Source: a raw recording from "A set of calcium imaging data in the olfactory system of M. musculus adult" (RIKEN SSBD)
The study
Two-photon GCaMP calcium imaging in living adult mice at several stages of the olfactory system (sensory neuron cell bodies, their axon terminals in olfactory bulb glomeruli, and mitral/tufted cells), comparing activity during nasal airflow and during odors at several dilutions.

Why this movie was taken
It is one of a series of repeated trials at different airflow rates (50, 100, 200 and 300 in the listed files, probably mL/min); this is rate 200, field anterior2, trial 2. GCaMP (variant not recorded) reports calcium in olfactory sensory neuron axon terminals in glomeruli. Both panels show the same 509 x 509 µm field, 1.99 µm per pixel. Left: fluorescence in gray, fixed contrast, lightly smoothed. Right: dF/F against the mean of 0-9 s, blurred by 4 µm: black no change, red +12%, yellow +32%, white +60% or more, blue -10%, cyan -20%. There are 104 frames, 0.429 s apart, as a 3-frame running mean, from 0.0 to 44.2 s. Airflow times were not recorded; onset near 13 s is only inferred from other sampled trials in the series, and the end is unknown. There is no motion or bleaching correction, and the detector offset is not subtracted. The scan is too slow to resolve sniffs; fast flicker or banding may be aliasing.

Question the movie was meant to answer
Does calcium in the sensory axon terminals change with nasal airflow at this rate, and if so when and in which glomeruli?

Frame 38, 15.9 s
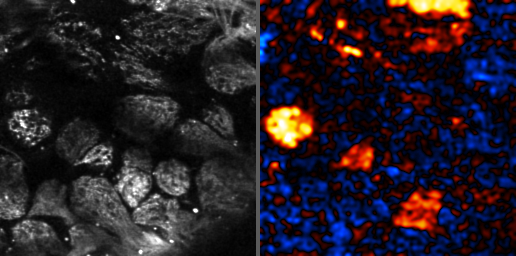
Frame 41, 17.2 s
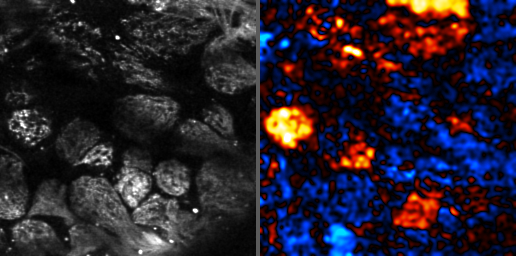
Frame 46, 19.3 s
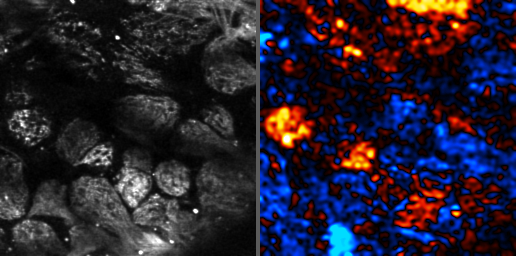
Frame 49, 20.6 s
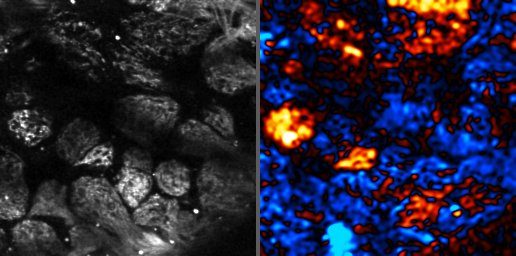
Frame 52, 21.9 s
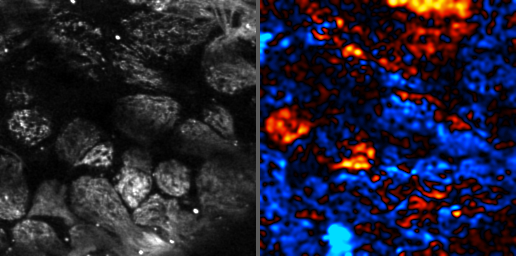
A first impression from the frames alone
One glomerulus loses presynaptic calcium signal during flow, late and slowly, while neighbours hold. Seen: a compact loss begins near 15.4 s, about 2 s after the first responders rise. It deepens steadily to about 22% below baseline by 19.7 s, starts recovering near 22 s and is within 2-3% by about 32-33 s, while adjacent tissue changes by only a few percent. The earlier notes report the same loss in every sampled repeat, deepest at rate 300. Established: sensory neurons can fire tonically from receptor basal activity or background odor, so their terminals have calcium to lose. Inference: flow removes tonic drive from one receptor population, for example by washing out a background ligand. A sudden stop of firing should give a prompt fall limited by GCaMP decay, so the delay and the roughly 4 s slide suggest a slow variable such as mucus ligand clearance, slow inhibition or local refocusing. The background does not mention suppressed glomeruli.

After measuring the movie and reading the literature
Nasal airflow dims one smell-input glomerulus
In all six recordings examined from one field of one mouse's brain, a small cluster of smell-nerve endings dimmed while air apparently flowed through the nose and other clusters brightened, then recovered within about ten seconds; why it dims is not tested.

What is missing comes first: there is no calcium-insensitive channel, z-stack, zero-flow trial, drug test or cell-body imaging of this receptor population, and airflow times are inferred. So the dimming is established, its cause is not.

Each glomerulus collects axons of one receptor type. Calcium there can fall below baseline only if the axons had a raised resting level. In all six movies examined (one field) one small glomerulus at the lower edge dims while others brighten: -29% at 17-22 s in the main movie, against -5% in the surrounding ring, recovering to -2.5% by 32-34 s. The other five movies give -18% to -50%. Of 18 glomerulus-sized regions sampled it alone lost more than 12%. Four smaller patches also dim in held-out movies, 6 of 6 each, so it is not unique. Many neighbours lose 3-12% in 200_2 and 100_2.

Could processing have made this? The 3-frame average blurs timing by about 1.3 s and was included in the fits; non-overlapping, unregistered frames show the same drop. The contrast clip inflates percentages but cannot create a reversible local loss. No pixel passes the same test before flow or after recovery, against 1323 during it. The single optical plane leaves focus change possible; in-plane shifts are at most 0.5 px and fine texture is kept, but fixed puncta did not provide a clean focus control.

The first reader's late, slow description holds partly. In five movies the fall starts 1.2-1.8 s after responders; in the one rate-300 movie it starts with them. Its time constant, 1.1-2.7 s, is only moderately longer than responder switch-off, 0.7-1.1 s. Recovery is slow, half complete at 26-28 s.

The best explanation, about 0.5 and inferred, is withdrawal of tonic drive from these axons. It persists at rate 50 when most responders have faded, and occurs at rate 100 with little nearby excitation. Apparent axon spots dim too, though identified only by eye. Against it, depth tracks total excitation (r = -0.95; -0.56 without the rate-300 movie), as lateral presynaptic inhibition (about 0.3) would predict; sources outside the field cannot be excluded. A vascular cause is about 0.1.

The nearest paper opened, PMC13116878, describes basal glomerular activity that can decrease. PMC7335155 reports inhibitory odor responses in sensory terminals, and PMC6597857 clean-air suppression in output cells. What remains is a decrease in sensory axons during airflow with no odor named. The likely source, Iwata et al. 2017, could not be read and may already show it in Fig. 1D.

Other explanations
1. Presynaptic GABA-B or D2 inhibition driven by active glomeruli, about 0.3. For: depth-excitation correlation (above), delay of 1-2 s, established ability to reduce terminal calcium influx; sources may lie outside the field. Against: large loss at 50 and 100 with weak nearby excitation; glomeruli next to strong responders do not dim comparably; apparent axon spots dim. No drug test.
2. Blood-volume absorption or vessel dilation, about 0.1. For: slow onset and recovery resemble a vascular response; 200_2 and 100_2 also show a broad 3-12% loss; no reference channel, vessels not mapped. Against: outline of one glomerulus, ring -6% to +1%, 50% loss at 300 beginning with the responders.
3. Local focus or tissue shift, about 0.06. For: no z-stack; fixed puncta were not a usable focus control; up to 0.4 px movement in the main movie. Against: texture kept, same outline in 6 of 6, adjacent glomeruli unchanged in fine structure.
4. pH or other indicator effects, about 0.03, untested.
5. Bleaching, display or averaging, about 0.01: recovers; see full report.

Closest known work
Nearest opened: PMC13116878. Same: glomeruli have unequal basal calcium, driven partly by endogenous and airflow-evoked sensory firing, which can fall (its 'Inhibited-glomeruli' to odorants). Differs: mixed-cell label, nostril plugging lowers activity, and no fall on airflow in the passages read. Left as new: a fall in a sensory-axon label during airflow with no odor named.
PMC7335155 (opened): inhibitory responses in OMP-GCaMP3 terminals and somata; odors and mixtures, not airflow. It cites Inagaki 2020, Xu 2020 and Pfister 2020 on receptor inhibition (not read; a check unavailable).
PMC6597857 (opened): clean-air inhalation suppresses some mitral and tufted cells; output cells, not sensory input.
PMC3027679 (opened): nasal flow without odor changes rat mitral/tufted patterns, including suppressive ones; output cells, electrophysiology.
PMC9352350 (opened): sensory-input maps; no matching suppression in passages read.
PMC5676773 (abstract only): odors inhibit basal firing in fly sensory neurons.

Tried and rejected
Eight fixed puncta as a focus reference: changes were inconsistent (several lie on responding or dimming tissue), so this focus test is inconclusive, not passed. Depth-excitation correlation as proof of lateral inhibition: r = -0.95 falls to -0.56 without the rate-300 movie, and the early-window value changes sign (-0.85 to +0.65). Rate grading: -0.83 to -0.70 without 300, with only five points. Responder switch-off fits in 200_1 failed (stepwise decline). The 200_2 onset fit is affected by a pre-flow dip of about 4%. 200_1 has repeated frames at 33.0-33.9 s, outside the drop.

